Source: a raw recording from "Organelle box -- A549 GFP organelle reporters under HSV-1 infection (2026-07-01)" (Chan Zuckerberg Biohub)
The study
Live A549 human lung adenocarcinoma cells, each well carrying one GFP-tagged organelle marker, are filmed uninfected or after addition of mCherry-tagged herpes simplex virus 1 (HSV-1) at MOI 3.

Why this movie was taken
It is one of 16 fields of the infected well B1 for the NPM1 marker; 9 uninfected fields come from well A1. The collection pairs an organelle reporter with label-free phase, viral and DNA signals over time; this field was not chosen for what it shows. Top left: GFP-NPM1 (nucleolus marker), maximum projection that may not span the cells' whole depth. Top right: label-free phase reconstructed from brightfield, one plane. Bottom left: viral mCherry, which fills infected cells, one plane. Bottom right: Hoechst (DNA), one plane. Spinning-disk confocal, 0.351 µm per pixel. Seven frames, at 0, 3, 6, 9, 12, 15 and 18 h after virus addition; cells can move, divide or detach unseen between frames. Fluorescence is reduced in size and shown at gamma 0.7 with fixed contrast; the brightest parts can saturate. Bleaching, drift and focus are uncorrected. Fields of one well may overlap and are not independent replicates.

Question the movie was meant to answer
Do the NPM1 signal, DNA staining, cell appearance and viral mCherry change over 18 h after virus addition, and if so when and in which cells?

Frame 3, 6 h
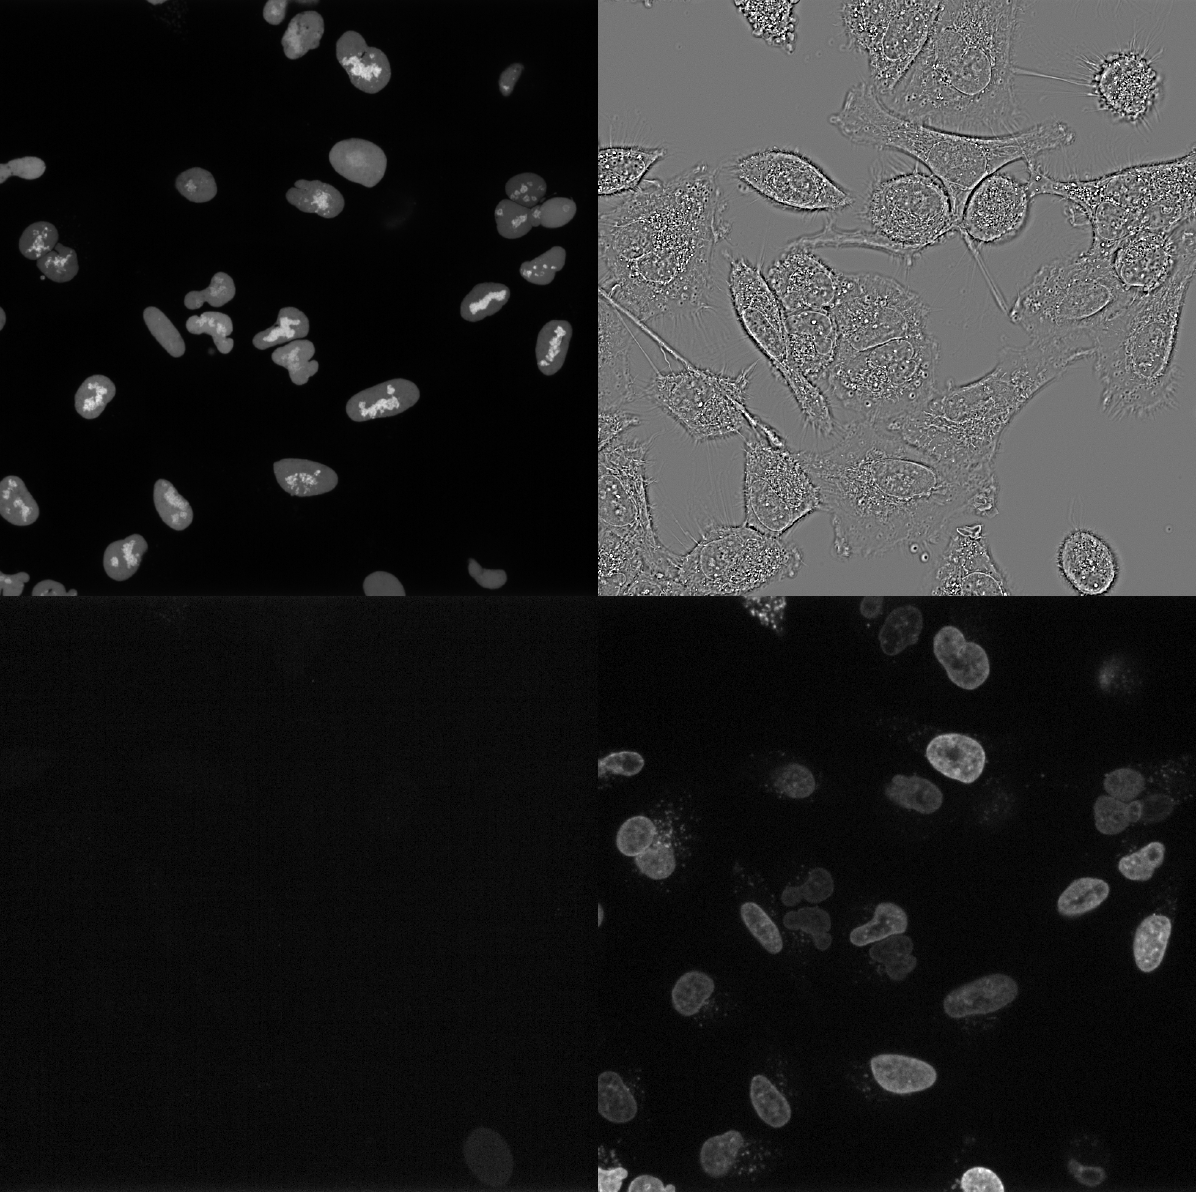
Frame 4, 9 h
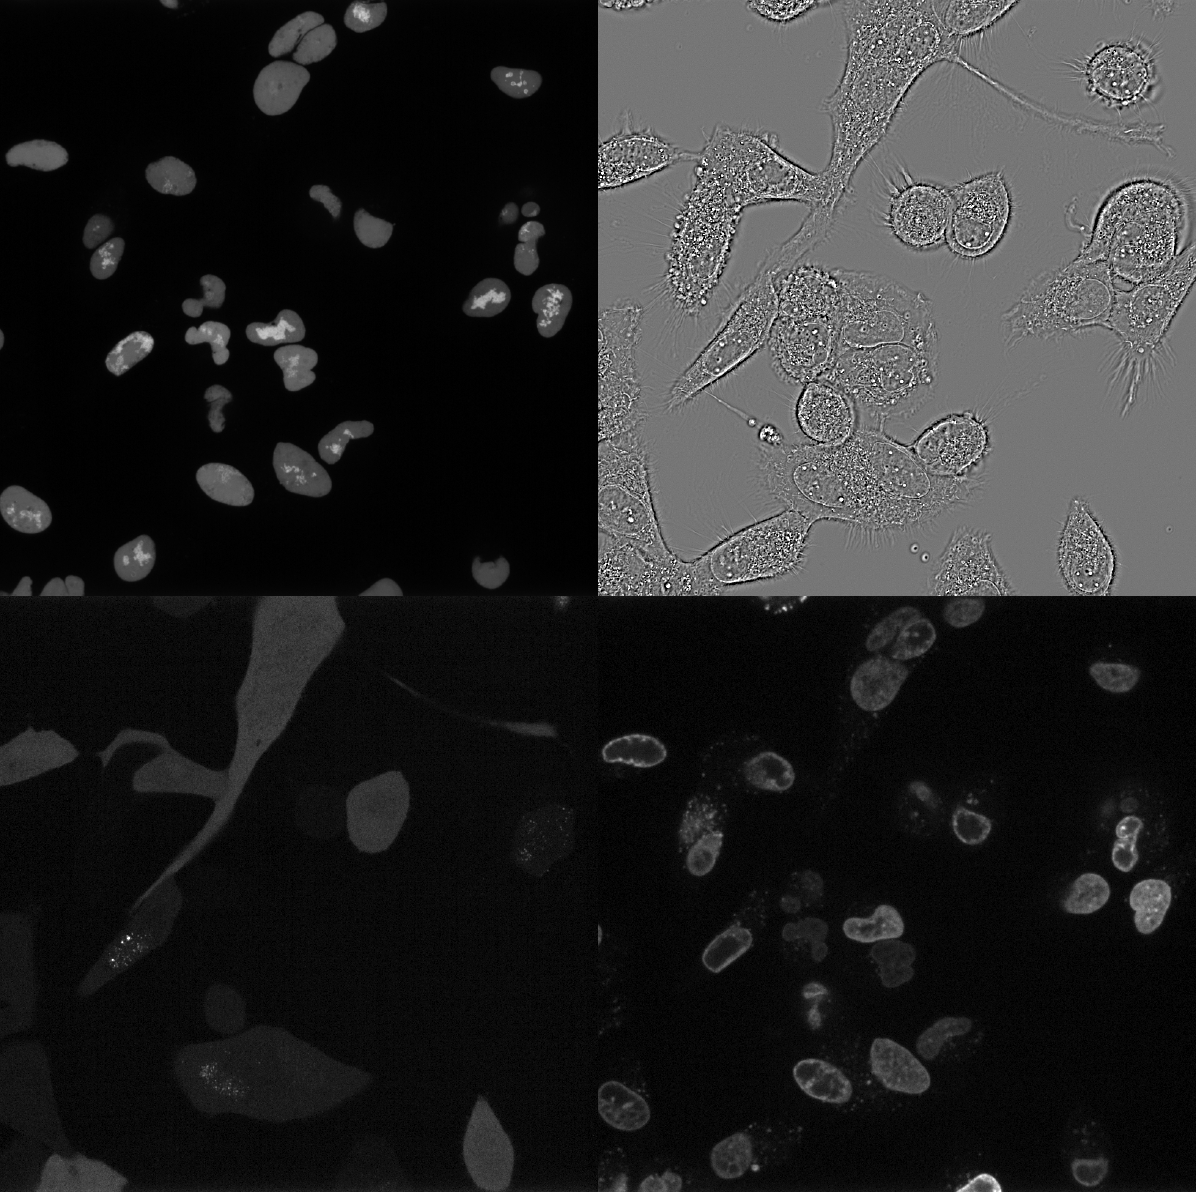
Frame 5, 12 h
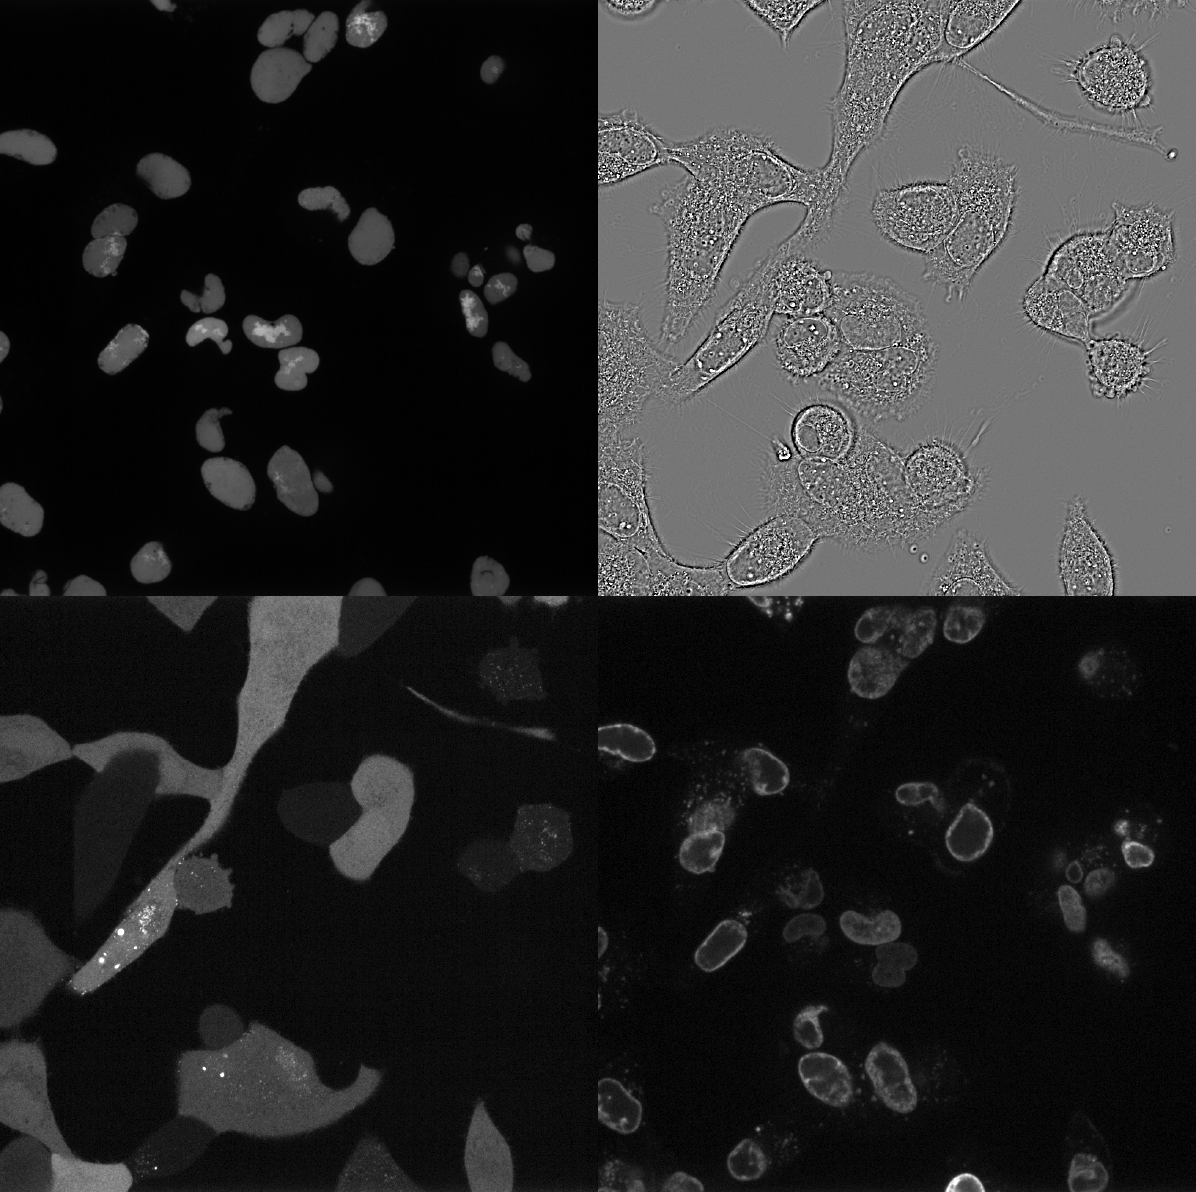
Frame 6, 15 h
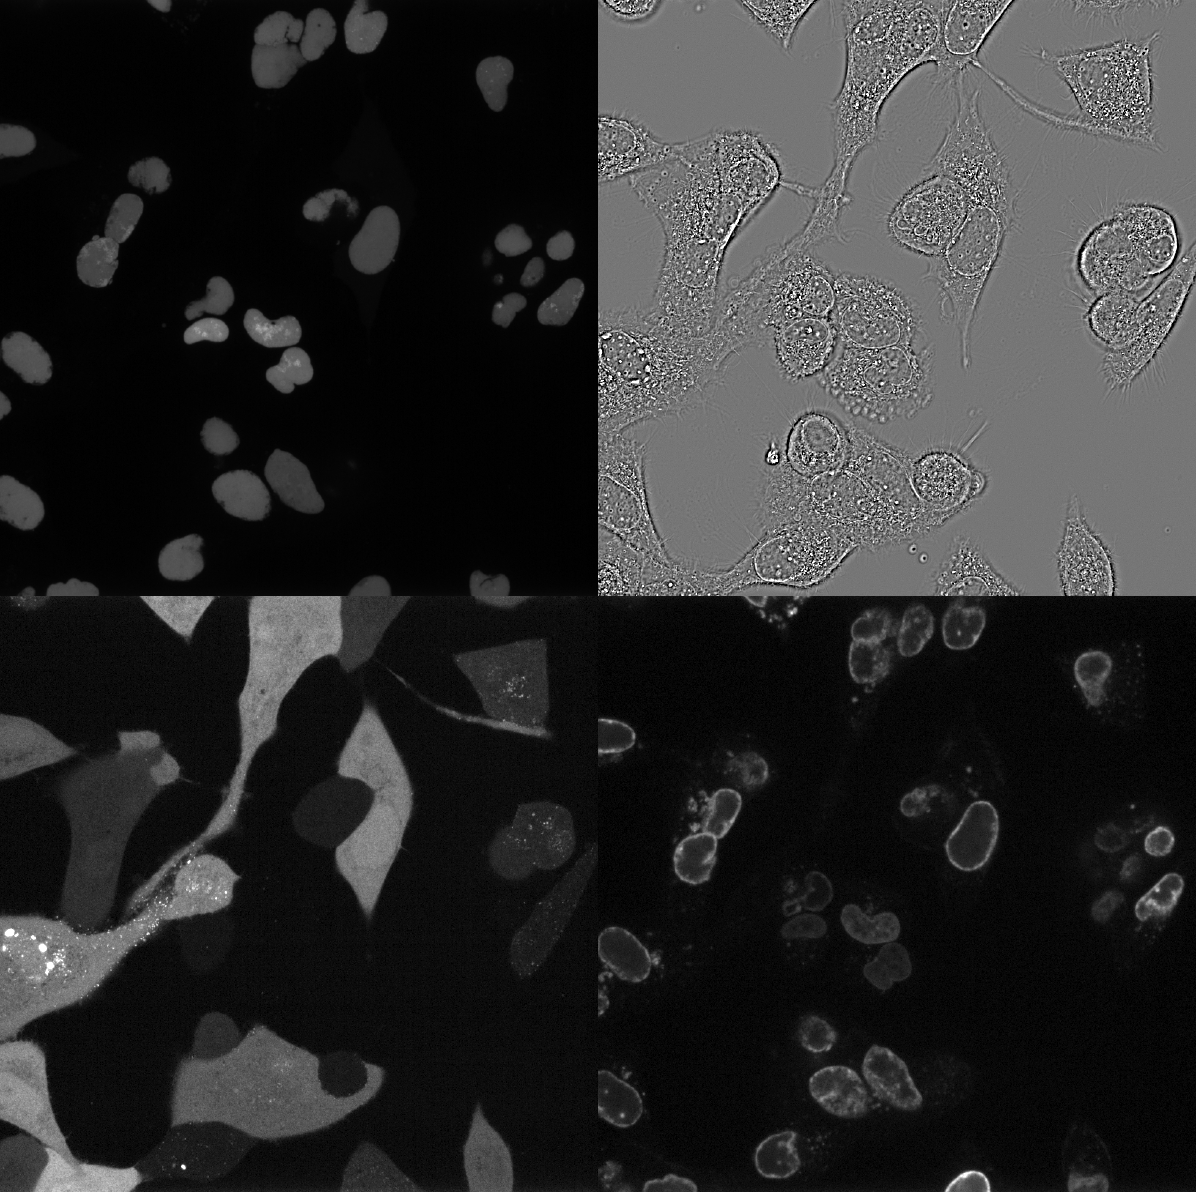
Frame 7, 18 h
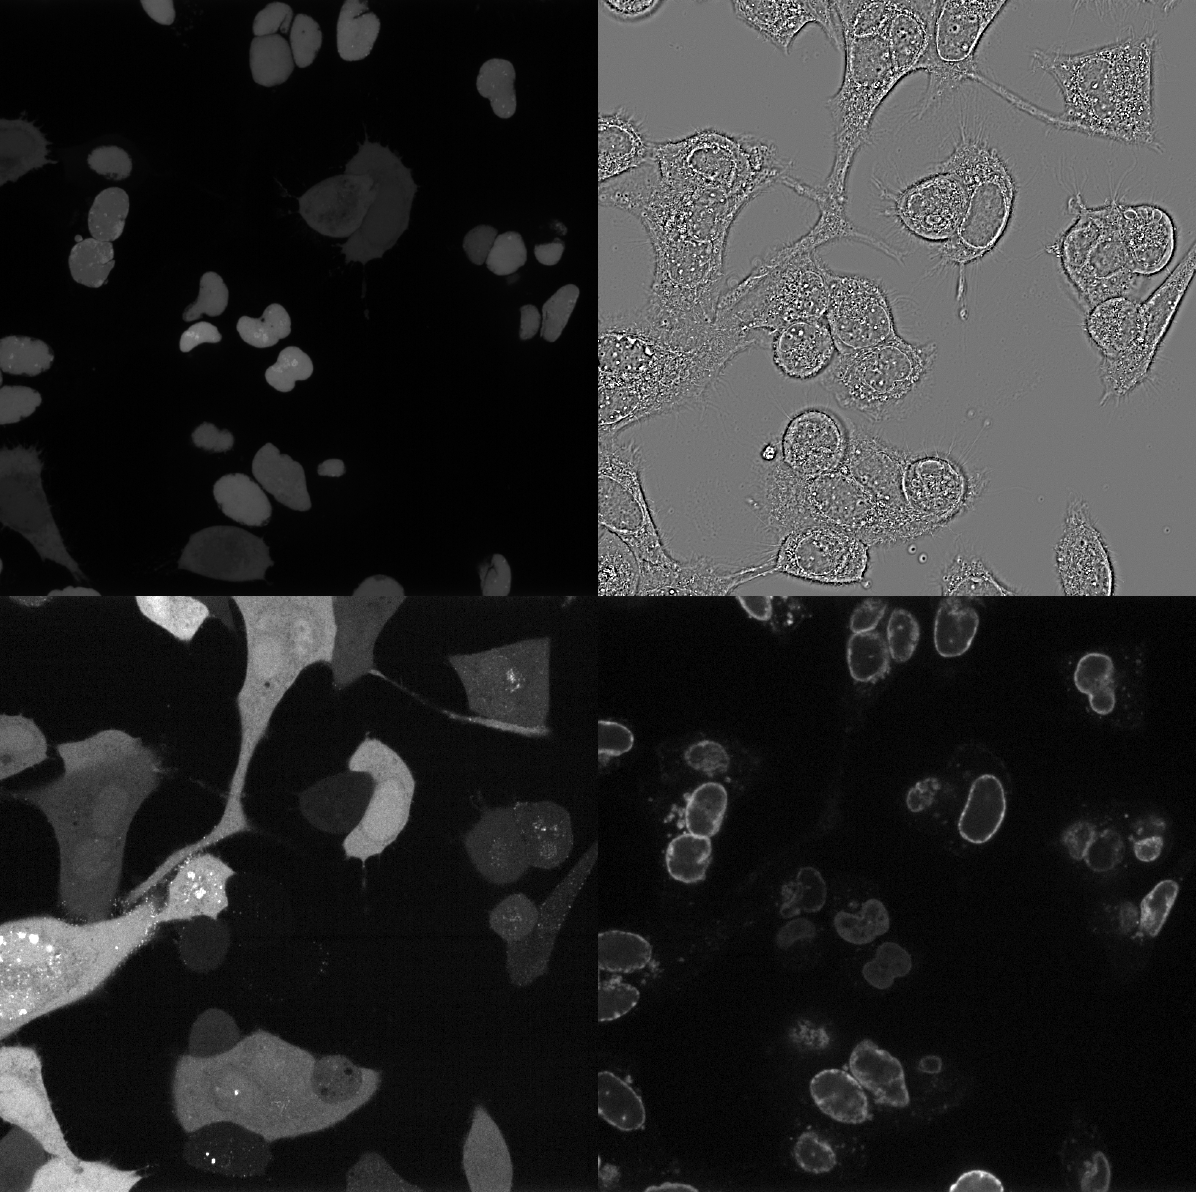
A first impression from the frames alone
Late escape of GFP-NPM1 into the whole cell, unrelated to viral reporter level. Seen: GFP is almost wholly nuclear until 15 h, when only a faint haze appears. At 18 h it fills a few cells, and in the pair cytoplasm and nucleus are about equally bright while summed GFP falls only by about a fifth. The bright pair member keeps its Hoechst rim. Two leaking cells are only weakly mCherry-positive, and the puncta-rich bright cell does not show comparable haze. Known: HSV-1 can dilate nuclear pores late in infection. Inference: a stepwise loss of nuclear retention in single cells, from leaky pores or envelope, changed transport, or cleavage that frees GFP, set by something other than reporter level.

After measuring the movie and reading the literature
Some infected cells abruptly lose nuclear protein retention
In 20 cells of one herpes-infected well, a tagged protein normally held in the nucleus was spread through the whole cell by 18 hours; in the 13 measured cleanly this happened within one 3-hour interval, and the eight that changed before 18 h had not recovered 3 to 6 hours later.

What cannot be tested comes first: there is no inert import reporter, lamin marker, membrane dye or blot, so why the protein leaves the nucleus is inference.

NPM1 lives in the nucleolus and in HSV-1 infection first disperses, a known effect linked to UL24. The question is the step after. In the main movie five of five named cells are whole-cell green at 18 h and had essentially nuclear GFP at 15 h. On linearised intensities the cytoplasm-to-nucleus ratio rises from 0.003-0.03 to 0.9-1.3 while nuclear GFP falls to 0.25-0.38. mCherry and cell outlines persist. Bleed-through or projection would not give nuclear loss and cytoplasmic gain together in single cells beside unchanged neighbours, though the maximum projection blurs the exact ratio. The 'fifth' of lost GFP was about 7%, and is not a mass.

It repeats in three of three other infected fields, all from one well: 20 cells against 83 retained nuclei at 18 h. In 13 of 13 cells with clean readings the change took at most one 3 h interval. Eight of eight cells that released before 18 h had not recovered, two after 6 h and six after 3 h.

Two uninfected fields also contain whole-cell GFP, about seven cells at 15 h alone. Eight control cells had condensed or re-forming nuclei and four were unclassifiable; at 18 h there was one unclassified edge cell. Infected leakers with a visible nucleus look interphase-like, so mitosis is not the general cause.

'Unrelated to reporter level' is too strong. Two main-movie leakers are at the 10th percentile of their field, but leakers overall are slightly, not significantly, brighter (AUC 0.57, p 0.34). Reporter level is a poor predictor; independence is not shown.

A barrier failure at pores or envelope fits best (about 50%). Against it, nine of 13 cells have more GFP in cytoplasm than nucleus, which selective export or crowded nuclei could explain. Freed GFP, death-related pore loss and altered NPM1 transport remain. A strict switch is also not shown: leakers were chosen by eye as whole-cell, some cells keep faint haze for hours, about 12 nuclei gave uninspected intermediate values, and haze did not predict release (p 0.64).

The nearest opened paper shows dilated pores and protruding nuclear material in fixed infected cells at 12-16 h (PMC6584977). What is left as new is the live single-cell timing and lack of recovery. No paper accompanies the record.

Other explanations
1. Cleavage or dissociation freeing GFP, about 15-20%. Small free GFP would also spread evenly. Nothing here excludes it.
2. Death-related pore demolition (caspases), about 15%, overlaps the best explanation. For: some leakers retract or round. Against: mCherry retained, 2 cells persist 6 h, no condensed Hoechst seen in leakers.
3. Changed NPM1 transport (export up or import down), about 15%. For: C/N above 1 in 9 of 13; NOP53 precedent. Against: fall of the nuclear pool to 0.22-0.47 within 3 h.
4. Mitosis, under 5% as a general cause. It accounts for 8 control cells. Leakers with a visible nucleus look interphase-like and 8 of 8 early ones do not recover. Cell M (other3) is nearly mCherry-negative (13-19), so its infection is uncertain; a further low-mCherry other2 cell at 9-12 h, without a nucleus in focus, was left out.
5. Fusion of the pair: against it, mCherry stays about 10-fold apart (385 vs 35).
6. Bleed-through, autofluorescence, display scaling or projection: do not explain a matched nuclear loss and cytoplasmic gain in dim-mCherry cells.
7. Haze as an early stage: 5 leakers had haze (A, C, G, H, M), but the ring measure did not separate 16 pre-release cells from 295 others (median 1.6 vs 1.4, p 0.64).

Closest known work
Nearest, opened: PMC6584977 (passages), Us3 and nuclear envelope impairment in HSV-1-infected Vero cells, fixed EM and STED, 9-24 h; dilated pores and protruding nuclear material at 12-16 h. Same: virus, hours, a structure that could let nuclear proteins out. Differs: fixed cells, no retention readout, no single-cell timing, no reporter level. Left as new: live single-cell timing of GFP-NPM1 release, its non-recovery over 3-6 h, and its weak link to reporter level.
PMC3019417 (opened): UL24 and B23/NPM1 redistribution. Same protein and virus; it covers the earlier nucleolar loss, not whole-cell release.
PMC5923502 (passages): NOP53 goes cytoplasmic under HSV-1, needing its export signal. Same kind of host protein; differs in protein and in regulated export.
Not opened (abstracts): PMC10476967 (caspases demolish pores); PMC13761373 and PMC9617480 (nuclear rupture without virus).
No live report of this in HSV-1 was found in nine virus-focused searches of titles and abstracts; that is not proof of absence.

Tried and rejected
- Automatic ring measure: found 13 of 20 leakers at 18 h. Leakers were then listed by eye and measured with hand-placed discs, unblinded.
- Two disc placements wrong (C, O), re-sampled. No usable prior reading for the cells P, Q, S, T; R's prior nuclear disc fell on the edge of a crescent, so R is not counted.
- 'Unrelated to reporter level': not shown. Leakers' mCherry median 285 vs 186, AUC 0.57, p 0.34, mean within-field percentile 0.60; in other2, 3 of 7 leakers match or outrank every non-leaker. A weak positive relation is not excluded.
- Haze as general precursor: not supported (p 0.64).
- 'Absent without infection': false as worded; at 15 h two control fields hold about seven cells with cytoplasmic GFP, and only morphology separates them from infected release.
- Retraction as general accompaniment: mCherry area 8,526 to 5,066 px in pair member A, 2,847 to 2,334 in J, but 7,069 to 6,866 in I.
- 'About a fifth' loss of summed GFP: about 7% here. In cell I the projected sum rose (154,691 to 218,827), which shows that it is not a mass measure.

